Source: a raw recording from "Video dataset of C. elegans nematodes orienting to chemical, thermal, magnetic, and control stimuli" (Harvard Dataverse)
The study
The authors film groups of worms on agar in chemical, thermal or magnetic gradients or fields and in matching controls, to compare how they migrate. The collection has one movie per assay in six conditions.

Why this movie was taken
It is experiment 13 of the current control for the magnetic assay. The coils carry the same current as for a 0.65 gauss field but antiparallel, giving no net field, only any heat or electrical disturbance. Wild-type (N2) day-1 adults, nominally 20-30, were placed together in a droplet at the centre of a 10 cm agar square; they can crawl away only once it is absorbed, at an unrecorded time. No fluorescent marker: greyscale USB-microscope view, worms small bright curves that merge when clumped and may leave or re-enter. About the central 36 mm is seen, roughly 56 µm/pixel (inferred). 360 frames, 5 s apart, about 30 min (inferred; no timestamps). Body undulations are not resolved. Background subtraction and dimming of static features also dim worms that stay put and leave dark halos around clumps. Fixed marks such as crosses, dots or rings are plate features, reflections or pen marks of unknown meaning. Image orientation is arbitrary.

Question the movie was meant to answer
How do worms move and distribute over time when the coils are powered but produce no net magnetic field?

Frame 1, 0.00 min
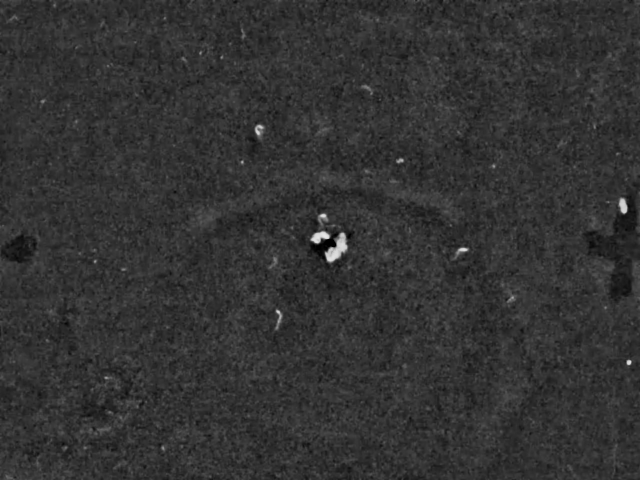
These are young adult C. elegans, each about 1 mm long, released together at the centre of bare agar. A worm crawls by passing dorsoventral bends along its body-wall muscles, driven by motor neurons; command interneurons such as AVA switch it into reversals and turns. In other work, worms taken off food first search locally with frequent turns, then turn less and disperse. Sensory neurons bias that turning: AFD detects temperature and, in contested reports, magnetic fields. Because the antiparallel currents cancel the net field, any directional bias here should come from coil heat, electrical disturbance, plate cues or chance, and the unbiased expectation is spread in all directions.

Most of the group probably still sits at the release site, where bodies merge into two dense lobes about 2 mm across in total, too packed to count. Surface tension in leftover liquid could be holding them together, though slow departure or mutual contact would look similar. One bent worm lies at the clump's edge, perhaps just freeing itself. Dispersal has already begun, since a few worm-sized, curved bodies lie alone several millimetres out on different sides, one tightly curled as if turning. A single frame cannot show their headings, and the fainter specks may not be worms.

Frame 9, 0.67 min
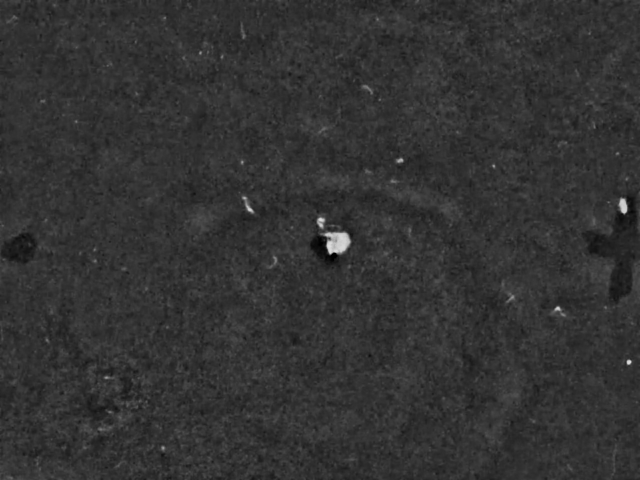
The group is contracting rather than dispersing: the two lobes join into one compact, rounded mass over about 40 s. Worms slide into contact along the gap, with individual bodies briefly distinguishable before they pack together. Residual liquid probably draws them together: in other experiments, surface tension of the water around worms holds them in clumps against the force of their muscles (PMC6379388). Active social clumping is less likely, since N2 carries the NPR-1 variant linked to solitary feeding in other work.

One loose worm crawls several millimetres back and merges with the clump, so not every lone worm is leaving. The curled worm straightens out of its turn, runs toward the level of the clump, swings closer, then backs away, probably by a reversal, as in local search. A third travels outward on the opposite flank, then nearly pauses with its body bent. These differing headings give no sign of a shared bias, though three worms are few.

The bent body at the clump's edge changes shape but stays there.

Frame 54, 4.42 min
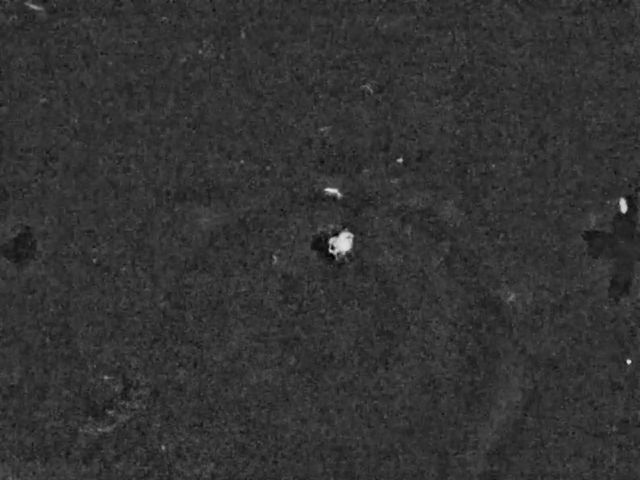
The release group remains mostly trapped but active: worms at its margin repeatedly protrude and tuck back, and by the end bent bodies enclose a small gap. That suggests muscle-driven writhing against weakening liquid adhesion, though no wave of departures follows. One worm does escape: the bent worm at the clump's edge creeps along the margin, detaches at about 2.6 min, then covers only about 2 mm, changing orientation. It was freeing itself from the start, but slowly.

The two free worms take different paths. One runs about 7 mm outward in 40 s, wanders there, turns back to within about 10 mm of the clump by 2.8 min, then heads out again to the view's edge, as expected if runs are interrupted by reorientation. The other, on the opposite flank, wanders in and out across the view's edge and is last seen there at about 2.5 min. Their opposing positions give no hint of a shared response to coil heat or electrical disturbance, but two worms cannot exclude one.

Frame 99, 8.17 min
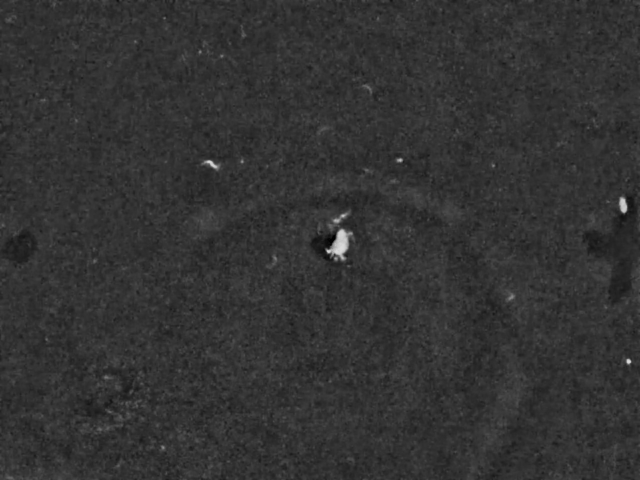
The release group is still held together. Its worms keep writhing: gaps between bodies close and reopen, several ends protrude at about 6.9 min, and the mass then packs into an elongated clump with ends still sticking out. No clear departure occurs, so muscle activity alone has not yet overcome what holds them, probably residual liquid.

The escaped worm slowly curves back, reaching the clump's edge by about 7 min and lingering there. It moves roughly ten times slower than the roamer, perhaps dwelling or dragged by a wet film.

The roaming worm turns back at the view's edge and makes runs of several millimetres, about 0.15 mm/s, broken by sharp heading changes. It ends about 9 mm from the clump, compared with about 22 mm at 5 min, so its outward heading was temporary. Such wandering fits undirected search, with no sustained pull by heat or electrical disturbance apparent in this one worm.

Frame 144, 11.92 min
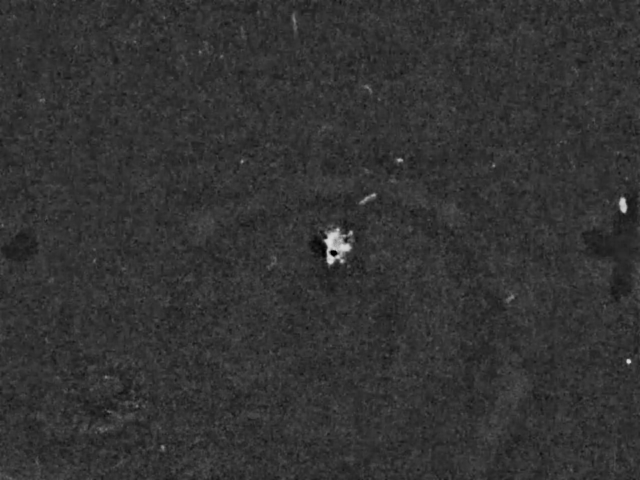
The release group is loosening without breaking up. Its elongated pack first becomes more compact, then turns ragged by 10 min as worms push their ends out. One curved body swings out along the margin at about 10.7 min, and by 11.9 min bodies ring a clear gap. This writhing looks more open than before, probably because the liquid film is thinning, but no worm clearly leaves, so adhesion or mutual entanglement still holds the group.

The escaped worm now creeps away again, nearly straight, about 2 mm in under 4 min, most of it in the first two. Its persistently low speed outside the clump suggests it is sluggish or still wet.

The roamer first comes slightly closer, then turns and heads out at roughly 0.2 mm/s, turns along the view's edge and leaves by about 9.8 min. A worm enters about 5 mm farther along the same edge at about 11.1 min, probably the roamer returning, and makes little net headway over the next 40 s. All this activity lies on one side of the clump, but so few worms, perhaps only two, cannot show a bias from heat or electrical disturbance.

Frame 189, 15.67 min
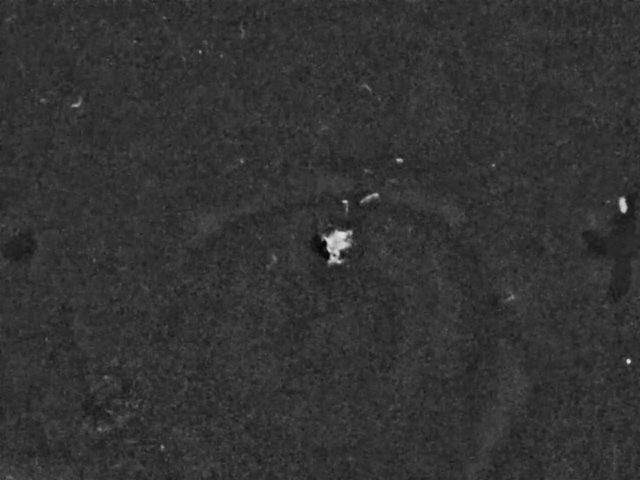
The hold on the release group is weakening enough for single worms to work free, but not for mass dispersal. A worm breaks clear at about 12.1 min and lies about 2 mm from the clump's centre by 12.25 min. It comes back to the margin, moves out again and curls up about 2.5 mm away at 13.6 min. Probably the same worm then skirts round the clump to the opposite flank by 14.1 min and has rejoined by 14.4 min. After a body stretches out at 15.3 min, a sharply bent worm again lies about 2 mm out by 15.7 min. Such short, curving excursions suit local search with frequent turning, or a wet margin that draws worms back.

The slow escapee has practically stopped, changing posture only slightly, which strengthens the case for a sluggish or stuck animal.

The worm near the view's edge lingers there, runs about 5 mm inward in 20 s, then turns round and runs back out, leaving view by about 14.4 min. A worm entering about 10 mm along that edge at 15.3 min, and about 17 mm from the clump at 15.7 min, may be the same animal. These changing headings show no steady response to heat or electrical disturbance.

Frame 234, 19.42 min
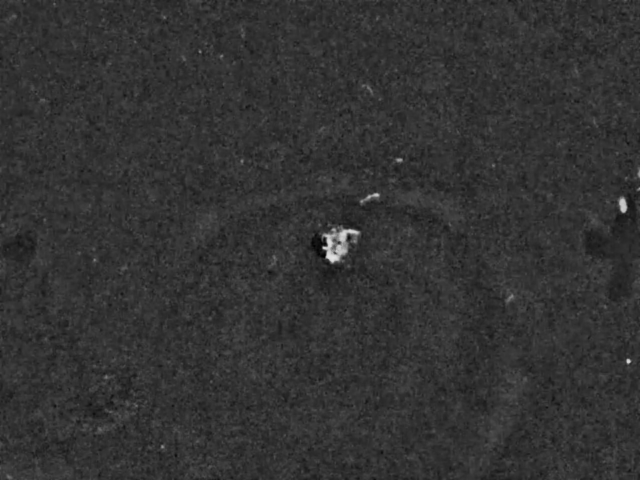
The release group is loosening into an open mesh, but it still loses and regains worms rather than dispersing. Its compact mass spreads by 16.9 min, and at about 17.1 min worms push out on two opposite flanks and both break free. Bodies later enclose several small gaps, although the darkest partly reflects the subtraction halo. Writhing is probably working against a shrinking liquid film, with entanglement a possible remaining hold.

Every worm that leaves comes back. The bent worm meets the slow escapee end to end at about 16 min, then retreats and rejoins the clump by 16.6 min. Of the two later leavers, one gets only about 2 mm out and rejoins by 17.9 min. The other runs about 5 mm in half a minute, lingers and turns for a minute, then crawls back at about 0.14 mm/s to rejoin by 19.4 min. An excursion of 5 mm over ordinary agar suggests that local search or attraction, and not only a wet margin, brings worms back.

The distant worm runs, backtracks and leaves over the view's edge by about 17.8 min. The slow escapee barely changes posture. Headings remain mixed, so no heat or electrical bias is evident.

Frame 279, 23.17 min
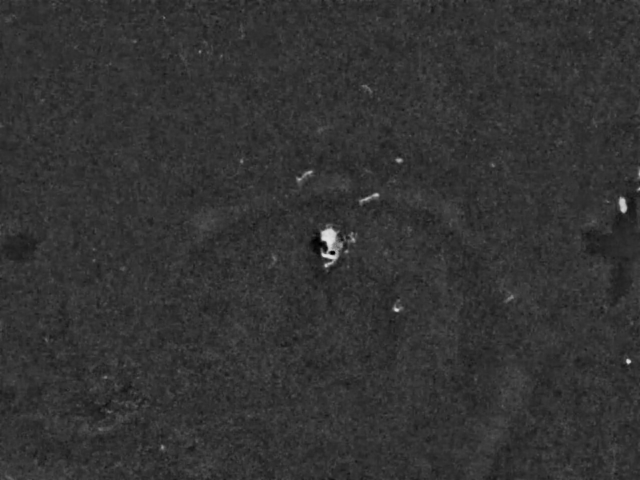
The release group is now letting worms get properly clear, two within the last minute or so, though most still hold together. Until about 22 min the worms only writhe, pushing ends out on different flanks and opening and closing gaps. By 22.5 min one worm lies free about 2 mm from the clump's centre. It runs and turns at about 0.16 mm/s and is tightly curled about 5 mm out on that side at 23.2 min, in a sharp turn. A second worm stretches out of a roughly opposite flank at about 22.7 min, is free by 22.8 min and is about 4 mm out at 23.2 min.

Near-normal crawling soon after release suggests that adhesion or entanglement, rather than weak locomotion, was holding these worms. The remaining mass is not clearly smaller, since loose packing and subtraction prevent a count. The slow escapee stays put.

The opposing departures fit undirected dispersal and give no sign of a shared heat or electrical bias, though earlier excursions ended in return.

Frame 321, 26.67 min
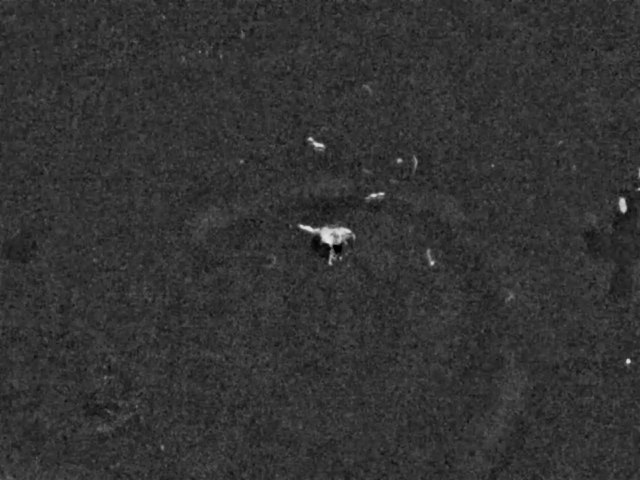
The release group is now leaking worms one at a time, with at least three other free worms besides the slow escapee by 26.7 min. The pack stays compact until about 24 min, when one worm leaves it, then turns ragged and gapped as bodies reach outward. At 26.1 min two worms lie end to end, projecting from the clump; the first crawls off at once and the second follows along the same line by 26.3 min, both near 0.2 mm/s. Another worm now stretches out on a different flank, so liquid adhesion is probably weak at the edge.

Free worms take very different courses. One wanders a few millimetres from the clump, then from 24.4 min runs about 13 mm outward at about 0.2 mm/s and leaves view at 25.4 min. The curled worm gets about 6 mm out, then turns and crawls back into the clump at about 24.1 min. The worm that left at 24 min pushes past the escapee, shifting it about 0.3 mm, runs on about 4 mm, then turns back and wanders. The escapee does not crawl away from this contact.

Most free worms are now on the escapee's side, which weakens my picture of evenly opposed departures. With so few worms and changing headings, chance or the film's uneven edge explains this as well as coil heat or electrical disturbance.

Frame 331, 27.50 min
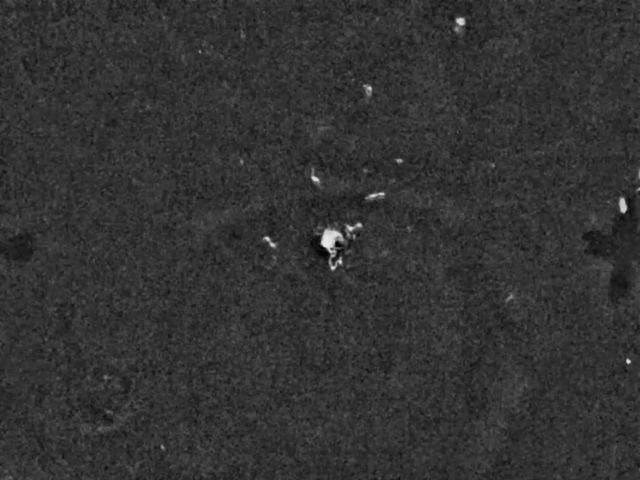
The release group lets another worm go while its margin grows more restless. The worm stretched out earlier first tucks back by 26.84 min. From about 27.25 min a different body pushes out sideways, is free by 27.4 min and ends about 3.5 mm from the clump, moving near 0.2 mm/s once loose. Others still bend outward on several flanks, so adhesion is probably weak now, at least at the edge.

A second worm passes on the escapee's flank at the same time, but it is best explained as a returner. The worm that had wandered on one lateral flank turns back, reaches the clump's margin at about 27.1 min, skirts it at a steady 0.2 mm/s and runs on past the escapee's side to about 3.8 mm. Contact with the clump therefore need not trap a worm.

Other free worms alternate between runs and pauses. One runs outward about 8 mm in 40 s, then nearly stops; another lingers for about 30 s before heading off at roughly 0.15 mm/s. The slow escapee stays put. Outward travel still favours its side, but the sideways exit argues against a uniform pull by heat or electrical disturbance.

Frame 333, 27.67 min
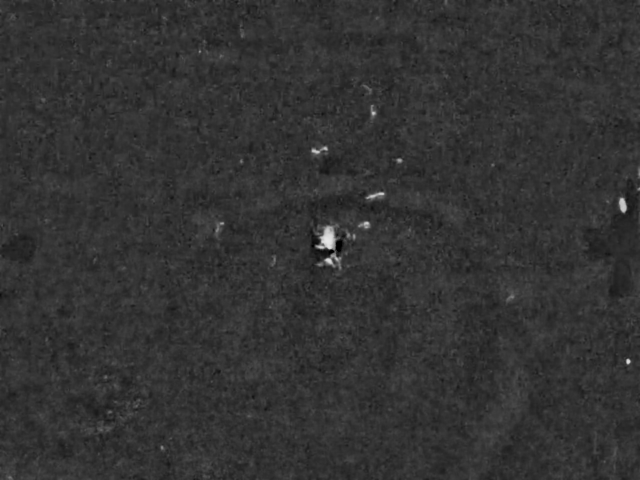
The release group keeps breaking apart over just 10 s. The worm reaching out on its escapee-facing flank comes clear and ends tightly curled about 2 mm from the clump's centre, probably in a sharp turn. On the far side, a looped body gives way to a small knot of worms joined to the main mass by only a narrow bridge. The dark gaps there are partly subtraction halos. The edge film is probably thin enough now for ordinary bending to pull bodies free.

The sideways worm runs from about 3.5 to 6 mm out at nearly 0.3 mm/s, brisk for a worm on bare agar, so its muscles and motor circuit were evidently not impaired by confinement. Another worm continues outward near 0.2 mm/s while swinging its heading, and the farthest leaves view. One that had paused instead comes back about 1 mm, by reversal or turn, then stalls. The slow escapee stays put.

These differing headings give no evidence of a shared pull by heat or electrical disturbance.

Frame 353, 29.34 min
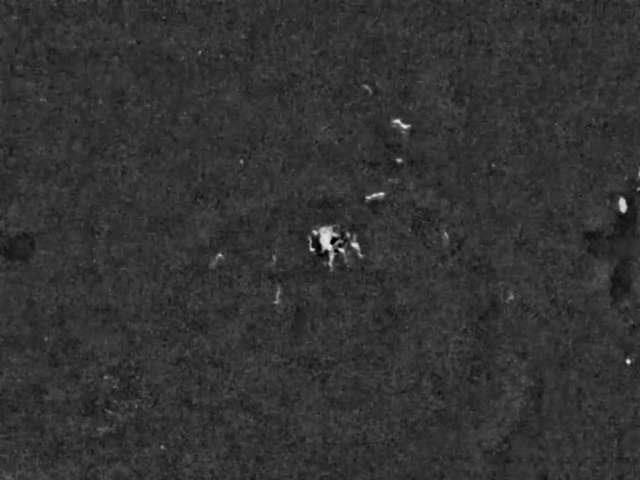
The release group keeps exchanging worms with the agar around it, though most remain tangled. At about 28.1-28.2 min three bodies reach out together from one flank. One runs free, swings round beyond the escapee and loops about 16 mm, at about 0.24 mm/s, back to the clump's opposite margin by 29.3 min. A second peels off at about 28.4 min and is about 6.5 mm out at the end. The third, probably the curled worm, hangs at the edge and tucks back in by about 28.8 min. Short captures at the edge suggest that a thin film and entanglement remain.

By 29.3 min bent and straight bodies fan from a smaller core. The body lying alongside one lateral flank is the looping worm arriving, while the one on the other flank is a clump worm lying nearly clear. The knot seen at 27.67 min did not split off; its worms shifted within the margin.

The sideways worm travels about 9 mm from the clump, lingers, then heads back inward. Two others roam far out on the escapee's side: one leaves view at about 29 min and the other comes back to within about 8 mm. The escapee stays put.

Free worms now lie on several sides, weakening the earlier one-sided picture. That fits undirected search, with no evident heat or electrical bias.

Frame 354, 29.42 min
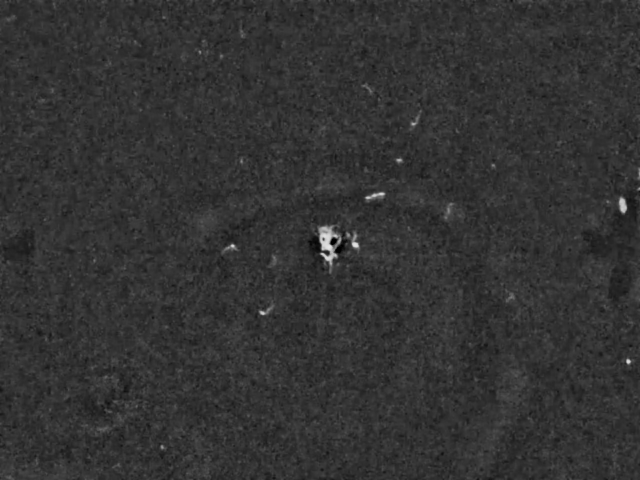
The release group draws in within 5 s, so its fanned-out shape was partly a passing posture rather than steady fraying. The worm alongside one lateral flank, which had just looped back, is no longer separate and has been taken into the clump. Bodies on the side away from the escapee close into a loop around gaps. The worm on the other flank stays apart but shortens into a compact shape, probably by bending sharply. Such quick reversibility fits writhing against leftover adhesion or entanglement, with returning worms readily recaptured.

Free worms crawl briskly in different directions. One runs about 1 mm farther out on the side away from the escapee, near 0.2 mm/s; another, on a lateral flank, comes about 1 mm closer to the clump. A third cuts across the opposite flank at about 0.25 mm/s, and a distant worm on the escapee's side swings its body while moving about 0.8 mm. The escapee stays put. These mixed headings strengthen the case for undirected search, although 5 s is too short to exclude a weak bias from heat or electrical disturbance.

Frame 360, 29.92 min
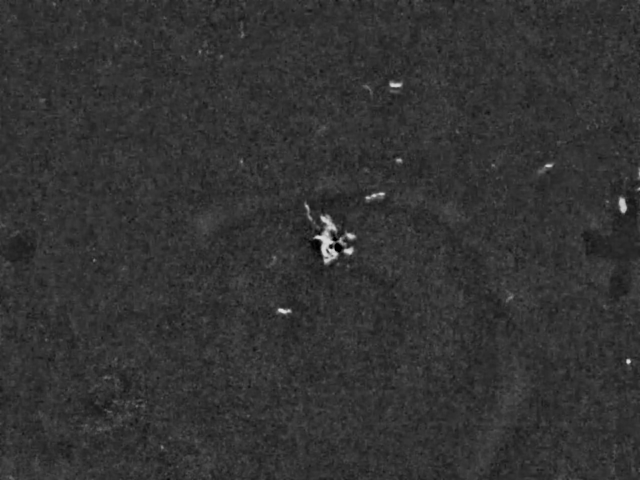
The release group still exchanges worms with its surroundings, regaining one and nearly losing another in 30 s. The compact worm beside it is linked back in within 5 s, so it was never truly away. The worm approaching on one lateral flank is probably the sideways leaver of 27.4 min coming home: it runs about 4 mm straight in, near 0.2 mm/s, and touches the margin by 29.8 min. Such a direct return could be chance, or attraction to moisture or worm-derived cues; one path cannot tell. Meanwhile a body works out of the neighbouring margin, toward the escapee's side, from 29.7 min and lies almost straight, nearly clear, by 29.9 min. Two others push out on another flank, then shorten back.

On the opposite flank a worm runs about 6 mm outward, also near 0.2 mm/s. Another heads out, then pauses and reorients; a third reverses direction and creeps back. The escapee stays put.

With most worms still clumped near 30 min, slow release and frequent return probably shape the distribution more than any heat or electrical effect; the mixed headings show no shared bias.

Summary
Adult worms crawl by alternating dorsal and ventral bends, and reversals and turns redirect their runs. Here that motor system was active throughout, but most of the group stayed at the release site. Two lobes of worms merged within about 40 s, probably drawn together by residual liquid. Until about 22 min the clump writhed, opening and closing gaps. One worm crept from its edge near 2.6 min, followed a curved path of about 8 mm and had practically stopped, about 3 mm from the clump, by 13 min. The four other worms seen to leave before 22 min made excursions of 2-5 mm and came back. A few free worms roamed, with runs of 0.1-0.3 mm/s broken by pauses and sharp turns. From about 22.5 min worms worked free more often and crawled normally, one leaving view at 25.4 min after a 13 mm run. Several still looped back, including two that touched the clump at 29.3 and 29.8 min. At 29.92 min the clump was open and ragged but still held most worms, with three other worms clear besides the stalled one. Thinning liquid and entanglement probably set the pace of release, although no film was visible, and frequent return slowed net dispersal further.

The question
The movie answers this partly. With the coils powered but no net field, worms remained mostly clumped at the centre (0.00, 8.17 and 23.17 min), and those that left moved in mixed, changing directions. At 23.17 min free worms lay on opposite flanks. By 27.67 min most were on the stalled worm's side; at 29.92 min two were far out on that side and one lay on the opposite side. I see no consistent heading, but perhaps ten or fewer worms dispersed, identities were sometimes lost, and others left view. Slow release is not peculiar to this plate: in four other control runs examined (three with sham current, one with the field cancelled) the group also stayed clumped at first, though release began anywhere from the first few minutes to after 20 min. A weak bias from heat or electrical disturbance cannot be excluded, nor can normal behaviour be confirmed without a current-off comparison.

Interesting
Release, rather than crawling ability, seems to limit dispersal: worms that came clear soon moved at 0.1-0.3 mm/s. I am fairly confident of the delay but less sure of its cause. In other work, surface tension of the water around worms held clumps together against their muscles (PMC6379388). Dyeing the droplet, varying its volume and comparing paralysed worms would separate capillarity from entanglement or active clumping; *npr-1* mutants would test social aggregation.

Worms differed sharply in activity. The early escapee stayed put from about 13 min, hardly changing posture, and shifted only about 0.3 mm when another worm pushed past it at 24.2 min. It could be injured, quiescent or stuck. That it stayed put is fairly certain, the cause unknown. A gentle touch, or transfer to fresh agar, would distinguish these.

Return to the clump was common, at least eight times: one worm at the start, several after short trips, and two after loops reaching 6-9 mm out. Another worm touched the margin at 27.1 min and crawled on, so contact does not always capture. Returns could be chance local search, or attraction to moisture or ascaroside pheromones; the ascaroside icas#3 attracts even solitary-strain hermaphrodites (PMC3254649). That returns are frequent is fairly certain, their cause is not. Comparing return rates with simulated random walks, empty wet spots and clumps of ascaroside-deficient *daf-22* worms would test it.

